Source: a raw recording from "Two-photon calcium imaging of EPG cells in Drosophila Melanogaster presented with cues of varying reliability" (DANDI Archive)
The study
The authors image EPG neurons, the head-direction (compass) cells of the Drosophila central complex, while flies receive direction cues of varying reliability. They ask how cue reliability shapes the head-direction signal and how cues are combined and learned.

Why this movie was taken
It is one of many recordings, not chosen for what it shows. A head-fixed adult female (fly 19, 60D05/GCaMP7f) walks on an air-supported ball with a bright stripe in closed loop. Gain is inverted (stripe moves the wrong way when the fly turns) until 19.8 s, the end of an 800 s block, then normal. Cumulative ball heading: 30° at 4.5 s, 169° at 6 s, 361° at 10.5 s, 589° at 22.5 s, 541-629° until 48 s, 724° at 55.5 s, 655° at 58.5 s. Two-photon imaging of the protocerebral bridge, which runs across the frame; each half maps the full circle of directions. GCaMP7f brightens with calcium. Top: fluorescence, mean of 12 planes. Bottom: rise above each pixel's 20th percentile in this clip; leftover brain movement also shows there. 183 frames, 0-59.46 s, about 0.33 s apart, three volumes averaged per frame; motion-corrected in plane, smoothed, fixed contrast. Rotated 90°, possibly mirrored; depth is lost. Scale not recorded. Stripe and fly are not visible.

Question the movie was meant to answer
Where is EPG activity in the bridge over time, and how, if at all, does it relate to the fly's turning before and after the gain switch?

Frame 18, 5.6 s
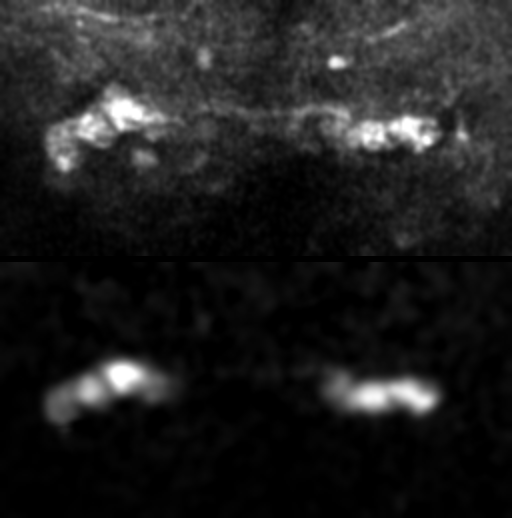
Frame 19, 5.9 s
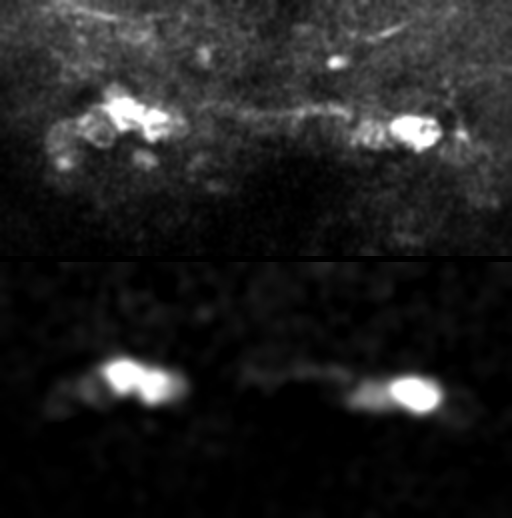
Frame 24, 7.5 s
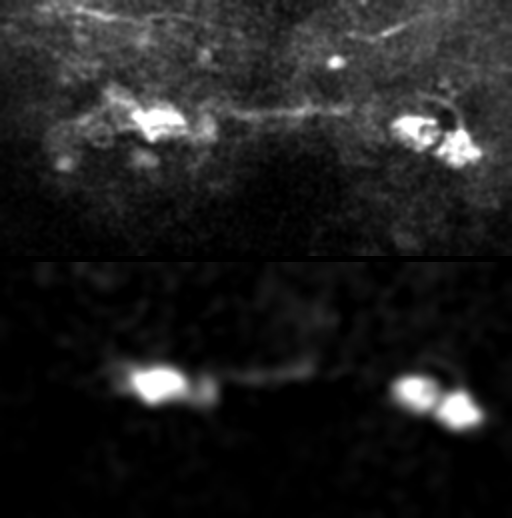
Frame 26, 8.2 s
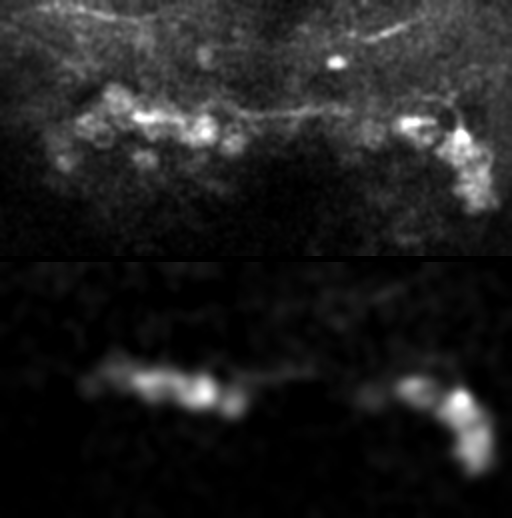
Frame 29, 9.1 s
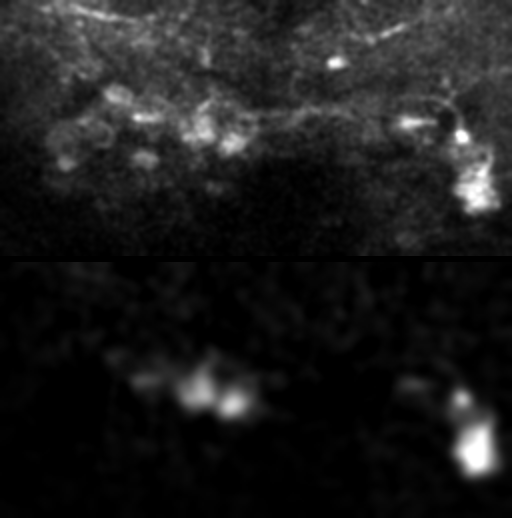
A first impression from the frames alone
The bump's relation to the fly's turning changes sign at about the gain switch, as expected if the stripe rather than self-motion sets its direction late in inversion. Seen: under inverted gain both copies move forward (toward the midline in one half, outward in the other) as ball heading rises, about 355° for 379° of ball rotation from 4.5 to 13.5 s. After the switch they move backward as heading rises (19.5-22.5, 27-28.5, 48-49.5 s) and forward as it falls (37.5-39, 55.5-57 s). Known: PEN self-motion input should have one fixed sign, while ring-neuron input follows the stripe. Inference: after nearly 800 s of conflict the stripe overrules self-motion, with a bump gain close to one rather than a compromise. A change within seconds needs no relearning at the switch. The ball readings are sparse and the stripe is not visible.

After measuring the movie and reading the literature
Fly's compass follows the stripe, not its turning
While a bright stripe was made to move the wrong way, this fly's internal compass signal also moved the wrong way in the two clear turns, and it moved the usual way again from about the moment the stripe was set right, much as the source paper already describes for flies that never relearn the stripe.

The cause could not be tested: the stripe is not visible, its logged position was not available, and ball heading comes every 1.5 s. What can be tested is the sign of the bump's movement against the fly's turning.

EPG neurons hold the fly's sense of direction as a bump of activity, copied in each half of the bridge. Self-motion should push it in one fixed sense for a given turn, while visual ring neurons pull it toward the stripe. Inverting the gain sets these against each other.

I traced the bridge in six movies. Under normal gain the bump moves opposite to the ball reading, in 43 of 49 informative steps over six flies and 13 of 13 in this movie. This is the positive control, and it agrees with the paper's convention. Late in inversion, this fly's bump swept forward from 4.5 to 9 s as heading rose, by 126-128 degrees in each half measured separately, and again at 16.5-18 s. The relation is more positive under inversion in 5 of 5 testable flies, pooled difference not reached in 5000 null draws; two flies are clear alone, one marginal, two weak.

Much is less tidy. The inverted epoch alone is not significant in this fly, with 3 steps each way. The bump stalled at 9-10.5 s and moved backward at 18-19.5 s, before the recorded switch. In short windows a static bump fits better than stripe or self-motion here and in two other flies. A computed stripe trajectory beats self-motion over the whole clip in three flies, ties in two and loses in one.

A bump gain near one does not hold up. Gain was 0.5-0.6 in the clear sweep, and most of the remaining circle was crossed in a dim, split state while the ball turned 48 degrees. Partial compromise or poor anchoring remains possible.

Could processing make this? Averaging planes and volumes loses depth and blurs timing by about 0.3 s, but should not reverse a sweep seen in both halves and under two phase maps. The one-minute excerpt and sparse ball samples matter more: they leave few turns, and fast turning can alias.

The source paper already reports the core result: flies that never remap follow the inverted stripe for the whole block (Fig. 6c, Fig. 7). The prompt return of the normal sign follows from that; I did not find it analysed. The observation is right in sign, overstated in size, and ordinary for this dataset.

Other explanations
1. Graded compromise, stripe winning in sign but not in full gain. A refinement of the best explanation. For: gain 0.5-0.6 in the clear sweep, then little movement at 9-10.5 s. Against: the dim period hides the path, and lag or an uneven visual map would look alike. About 45% within the best explanation.

2. The bump was poorly anchored late in inversion and moved forward by chance in two turns. For: 3 same / 3 opposite steps, static bump fitting windows best, inverted epoch alone not significant. Against: a smooth sweep tied to the turn in both halves, and the same lean in 4 of 4 other testable flies. About 18%.

3. The logged ball channel changes sign with gain and the bump always follows self-motion. For: would give a flip in every fly, as found. Against: the record calls it heading on the ball, Methods take fly motion from FicTrac, and the paper itself reports stripe-followers. Cannot be tested without raw channels. About 5%.

4. Successful inverse remapping: predicts backward movement in late inversion, opposite to the sweep. Under 2%.

5. Imaging or display artefact. Unlikely, see full report. Under 1%.

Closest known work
Nearest: PMC12321575 (opened), same dataset and phenomenon, the bump following the inverted stripe through the block in flies that do not remap. Left over as not described in the passages read: the return of the normal sign within about 2 s of the switch back, which follows directly from stripe-following, and the partial gain, which I cannot establish.

PMC11365315 (opened, ring attractor model): output dominated by the external cue at low, normal and high gain, said to match Seelig et al.; no inverted gain in the passages read, and a model rather than a recording.

PMC9286743 (opened in part, model): can learn gain -1 only after about 20 h; states that vision controls the bump more strongly than self-motion.

PMC12724720 (opened around keywords): EPG plasticity, no inverted-gain result in the passages seen.

PMC4704792 was a guess at the Seelig and Jayaraman paper, not in the open collection and not read.

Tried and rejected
Simple unwrapped regression: misleading because of ambiguous half-turn jumps and the dim period. Circular offset strength per epoch: 0.43 with vs 0.30 against in the main inverted epoch, not decisive. Full-circle return at 13.5 s as evidence of gain one: rejected, most of the travel happened while the ball barely turned. Fly 29 as a replicate: rejected, no turning before the switch. Step counts as independent trials: not claimed; a circular-shift test replaced them. In fly 26 after its switch, many 1.5 s steps exceed 100 deg, so direction there can alias.

